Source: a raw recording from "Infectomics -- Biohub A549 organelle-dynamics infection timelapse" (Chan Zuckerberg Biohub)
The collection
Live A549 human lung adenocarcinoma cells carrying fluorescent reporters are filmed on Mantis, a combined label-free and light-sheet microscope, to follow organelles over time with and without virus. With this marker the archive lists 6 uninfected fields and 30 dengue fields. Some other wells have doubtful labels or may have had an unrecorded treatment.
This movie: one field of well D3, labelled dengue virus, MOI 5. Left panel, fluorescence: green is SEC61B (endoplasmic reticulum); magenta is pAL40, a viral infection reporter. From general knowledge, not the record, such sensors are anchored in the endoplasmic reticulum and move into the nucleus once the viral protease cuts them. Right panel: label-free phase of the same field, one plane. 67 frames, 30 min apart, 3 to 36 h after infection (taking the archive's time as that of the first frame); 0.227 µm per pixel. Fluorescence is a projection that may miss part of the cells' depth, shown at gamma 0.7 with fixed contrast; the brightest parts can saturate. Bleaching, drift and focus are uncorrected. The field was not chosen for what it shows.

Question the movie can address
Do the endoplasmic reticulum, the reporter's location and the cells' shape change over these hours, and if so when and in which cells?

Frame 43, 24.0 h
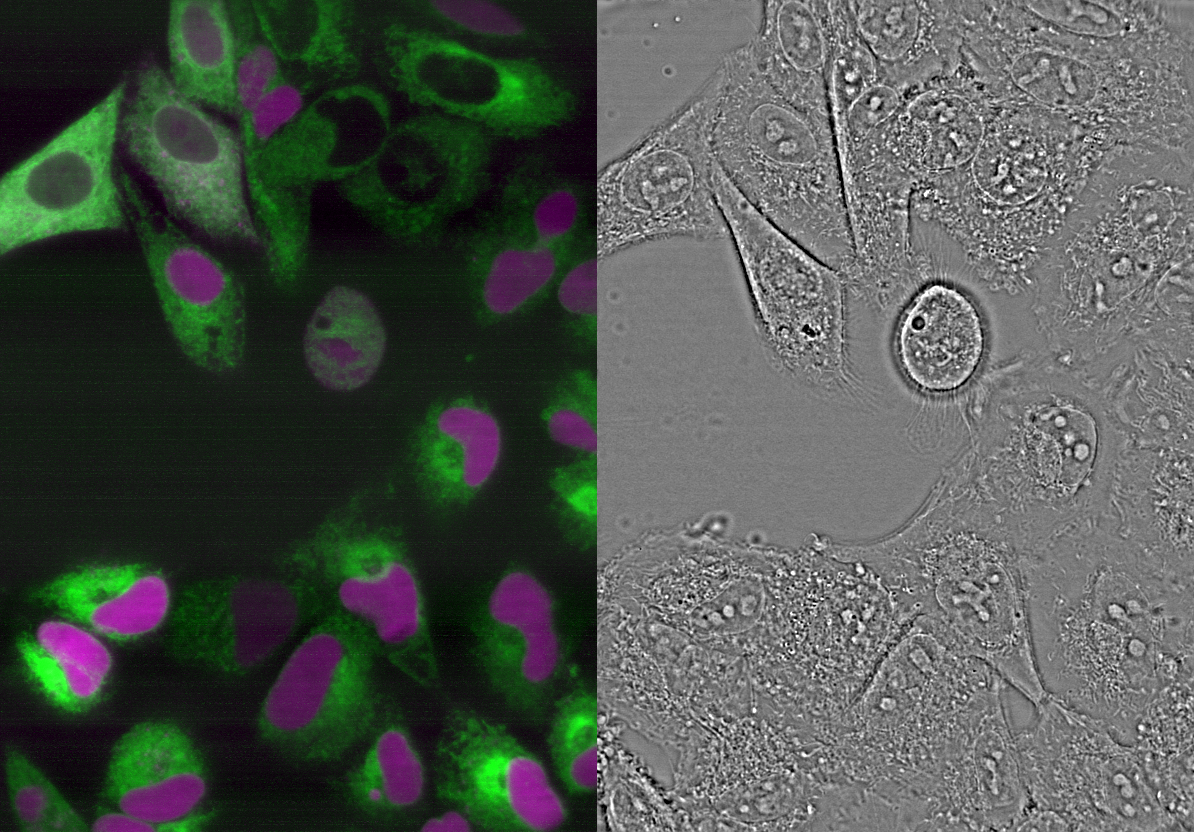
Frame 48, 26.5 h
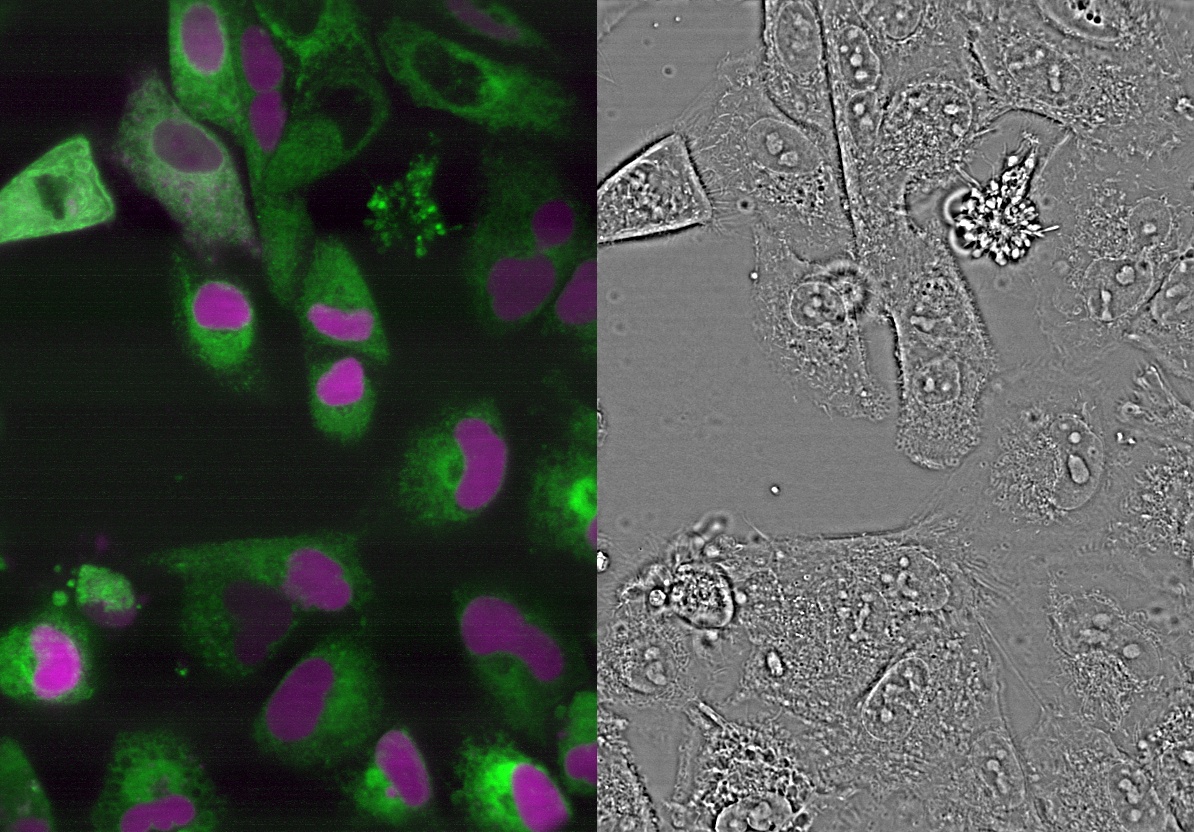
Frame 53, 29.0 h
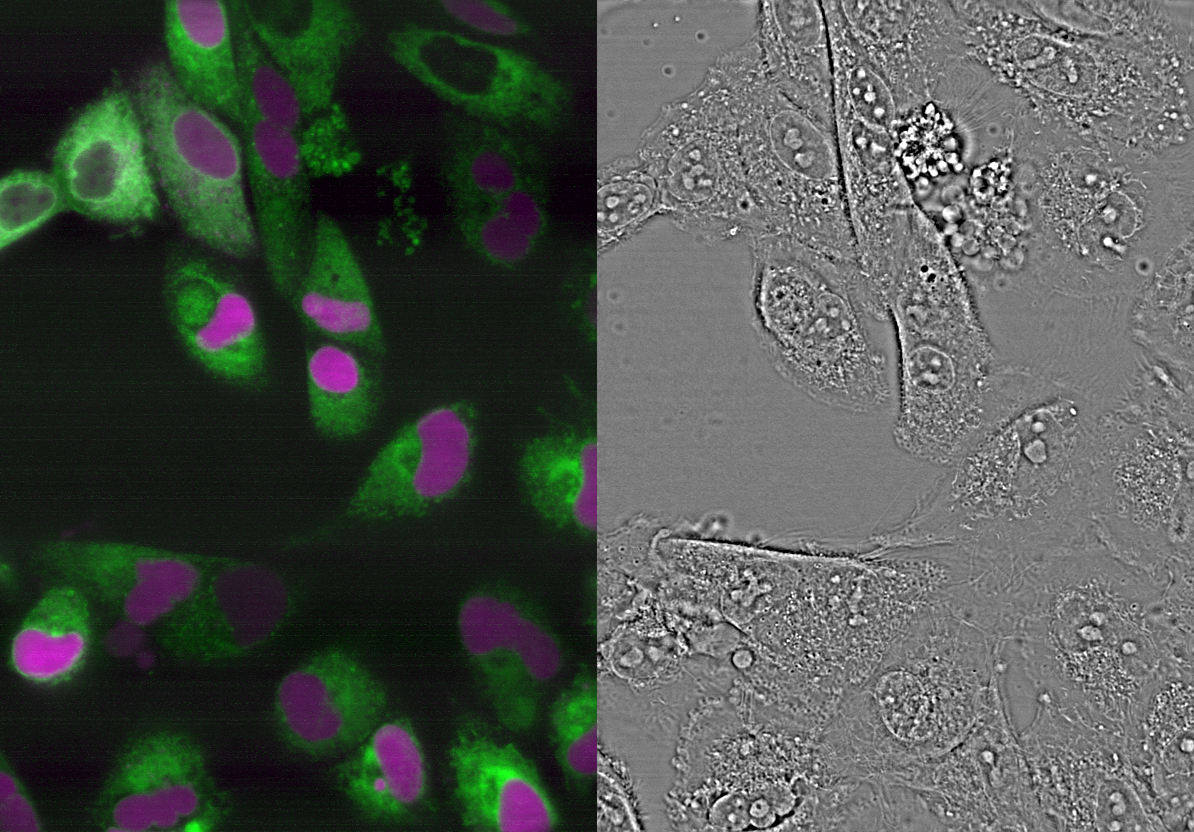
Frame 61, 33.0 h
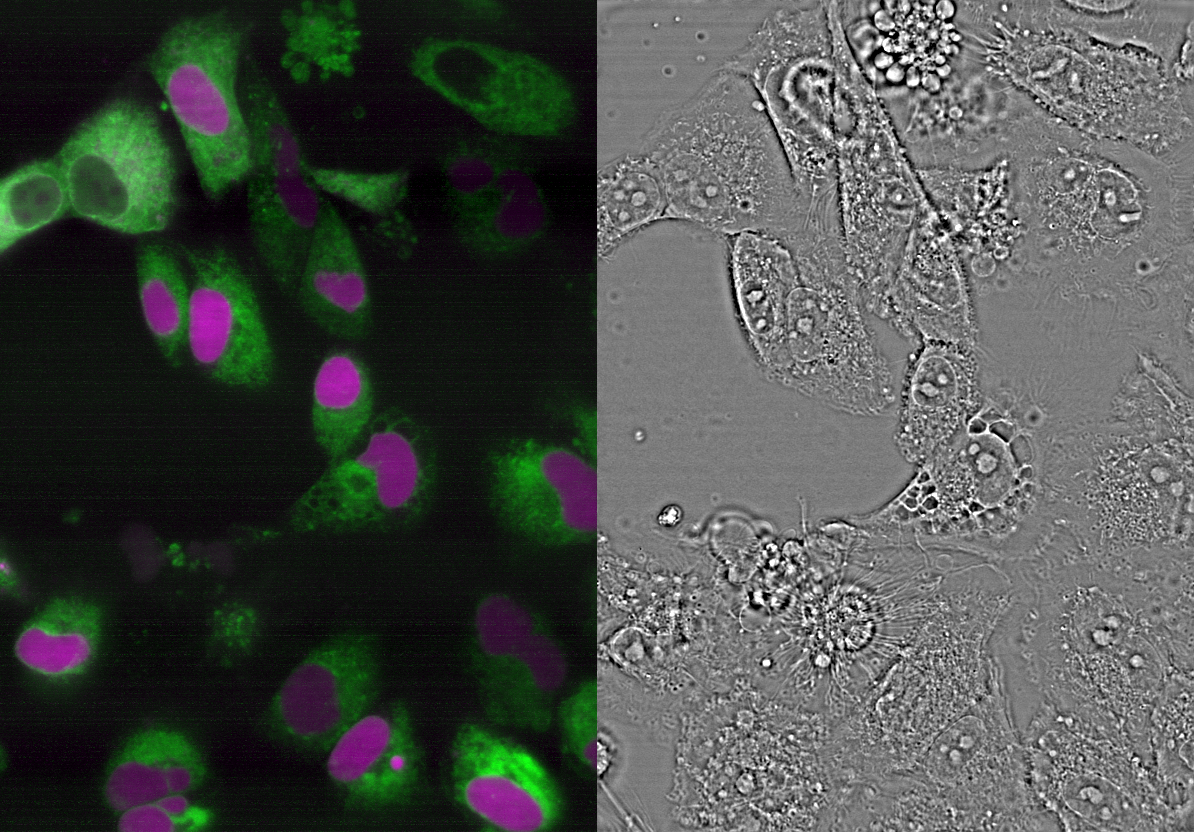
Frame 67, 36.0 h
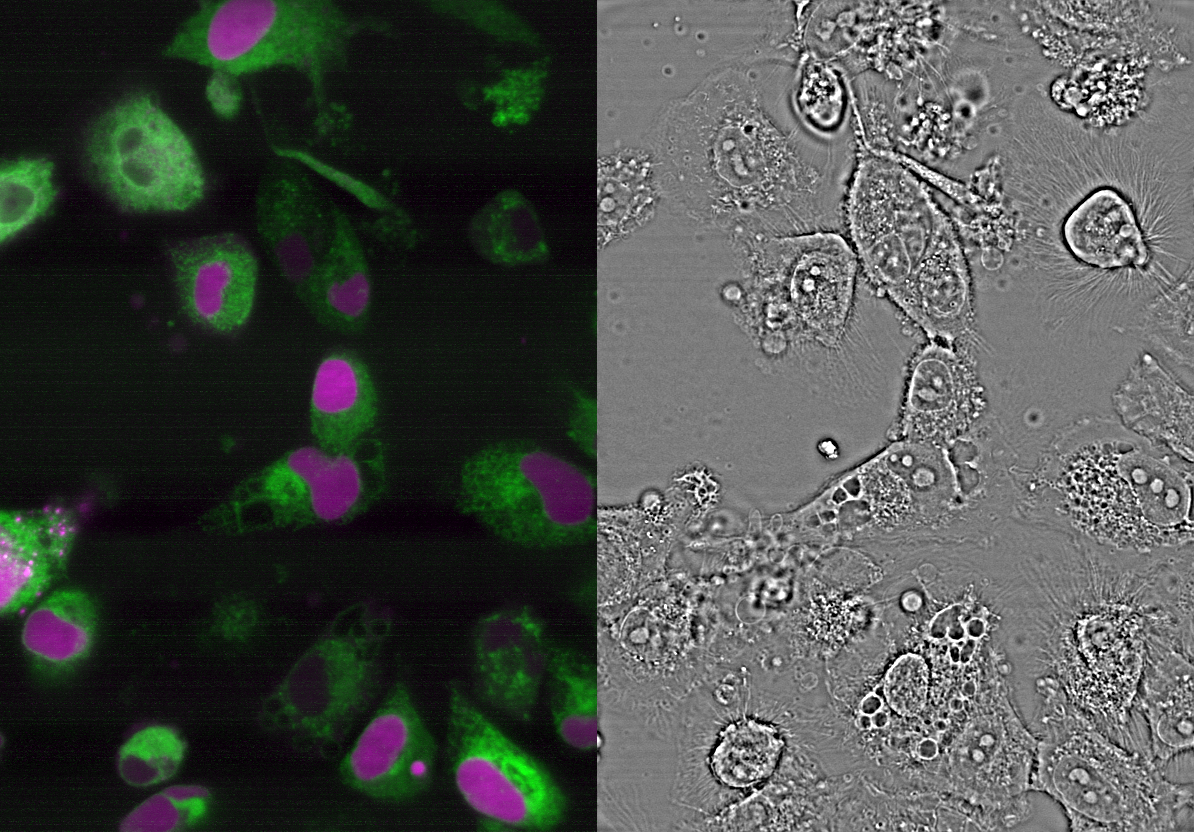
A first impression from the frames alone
A daughter cell seems to be engulfed by its sister, loses its visible nuclear reporter, escapes alive, then dies. Seen: at 25.5-26.5 h a round, phase-prominent body sits beside or on the left cell. By 27.5 h phase shows one smooth oval cell, while SEC61B outlines a sphere with a pAL40 core that dents the cell's nucleus into a crescent. The core fades by 29-30 h, then a separate spread cell with a reporter-filled nucleus is present at 31-32 h, and it is blebbing debris by 34 h. The body's loss from phase as the sphere appears favours real enclosure over simple overlap. Known: entosis can follow mitosis, and inner cells can escape. Inference: a transient sister-in-sister entosis or failed separation. A sister moving vertically through the projection remains possible.

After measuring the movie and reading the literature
Late-spreading daughter cell nests against its sister, then dies
In one event in one movie, a daughter of a dividing cell with an active dengue reporter stayed round, pressed into its sister for about three hours and dented the sister's nucleus, then spread out beside it and died; full swallowing is not shown, and the apparent loss of its nuclear signal is best explained by the nucleus leaving the imaged layer.

This is one event in one movie, and the test that would settle it, a z-section or membrane marker, could not be run. The rim test that could be run spoke against complete engulfment.

The left cell of the central pair rounds for division at 24.5-25 h, its reporter dispersed. By 25.5 h one daughter spreads; the other is a phase ball at its upper right, nearly absent from fluorescence, so outside the imaged slab. At 27.0 h the ball is gone. Phase, a single plane, shows two nuclei with nucleoli side by side in one smooth outline, and SEC61B shows a sphere with a reporter core against a dented sister nucleus. For three hours an ER-poor gap partly separates the two. At 30.5 h the second cell is spread with its own edge; it blebs at 33.5 h and is debris by 34-34.5 h, while the sister lives.

Two parts of the first reading change. The nuclear reporter is probably not lost: core and nucleus-shaped ER void disappear and return together, and the cytoplasm stays at 0.013-0.018 above background against 0.08-0.09 in mitosis. The core also dims slightly, but a nucleus leaving the slab explains all of this. And enclosure is not shown: sister ER or nucleus borders 11 of 12 sectors at 27.0 h but 6-8 of 12 afterwards, with the left side open in 6 of 6 frames. The daughter emerges there. Some upper sectors may belong to a neighbour, and an ER-free layer or a rim touching the disc would be missed.

Could the projection have produced this? It could merge cells at different heights and it explains the vanishing nucleus. It does not readily explain the dent, or the two nuclei in one phase plane. Crescent nuclei alone are weak evidence, since they occur without an inner cell here and in D4.

I favour a daughter slow to re-attach that nested in its sister and re-spread (about 0.55), over packing (0.24) and brief full entosis (0.15).

The nearest paper opened, PMC5505699, already reports mitosis-driven entosis including one daughter invading the other; escape is also published (PMC6076230, PMC7563411). PMC6076230 found no evident engulfment in A549, which lowers the prior. What is left as new is at most one unproved example in a dengue-labelled well. None of five other movies showed a recognised case, but that survey was sparse and the detector failed its control. Mechanism, a role for dengue, and whether nesting caused the death are untested.

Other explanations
1. Packing or overlap without a pocket, about 0.24. For: C-shaped rim; kidney-shaped nuclei beside dense ER with no cell inside occur in this movie and in D4, so the crescent is not specific; a projection can merge levels. Against: sister ER arcs follow the disc at upper right and lower left at f51-53; two nuclei share the phase plane at f49. 2. Complete transient sister entosis with live escape, about 0.15. For: post-mitotic timing, round inner cell, crescent nucleus, 11 of 12 sectors at f49, smooth common outline in phase. Against: open left side in 6 of 6 later frames; A549 reported not to engulf (PMC6076230). 3. One cell with a juxtanuclear ER ring, or regressed cytokinesis, below 0.02: two nuclei at f49, two cells later. The remainder is unassigned. Separate question, real loss and re-import of the reporter, about 0.05: core dims slightly as it shrinks, but the ER void disappears too and the cytoplasm does not brighten. Death caused by nesting: untestable with n=1; other cells in the field also bleb and die.

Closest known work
Nearest, PMC5505699 (opened, find passages and results section): mitosis-driven entosis in adherent 16HBE, MCF7 and HCT116, including one daughter invading the other. Same: timing and sister pair. Differs: full internalisation shown in 3D, inner death the main fate, no virus, no A549 in the passages read. PMC6076230 (opened, find passages): engulfed cells often entering or leaving mitosis; escape, division or death as fates; engulfment not evident in A549. PMC7563411 (review, opened, find passages): inner cell can leave undamaged; its abstract describes the crescent host nucleus. PMC9640912 (abstract only): live reporter of dengue protease and ER; abstract mentions no cell-in-cell. PMC7864402 (start of abstract only): non-professional phagocytosis and cell cycle. A search for cell-in-cell with dengue or Zika returned nothing relevant. Left as new: at most one unproved A549 example in a dengue-labelled well.

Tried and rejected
Automatic ER disc-gap-rim detector over six movies: failed its positive control; inspected hits were nuclei, debris, mitotic or ordinary cells. Fitted rim coverage: centre and radius unstable, replaced by fixed-centre polar profiles; both reported. Upper green cluster, f19-34, checked as a second case: no inner nucleus or separate cell, a juxtanuclear ER ring. Two scripts failed on an import.

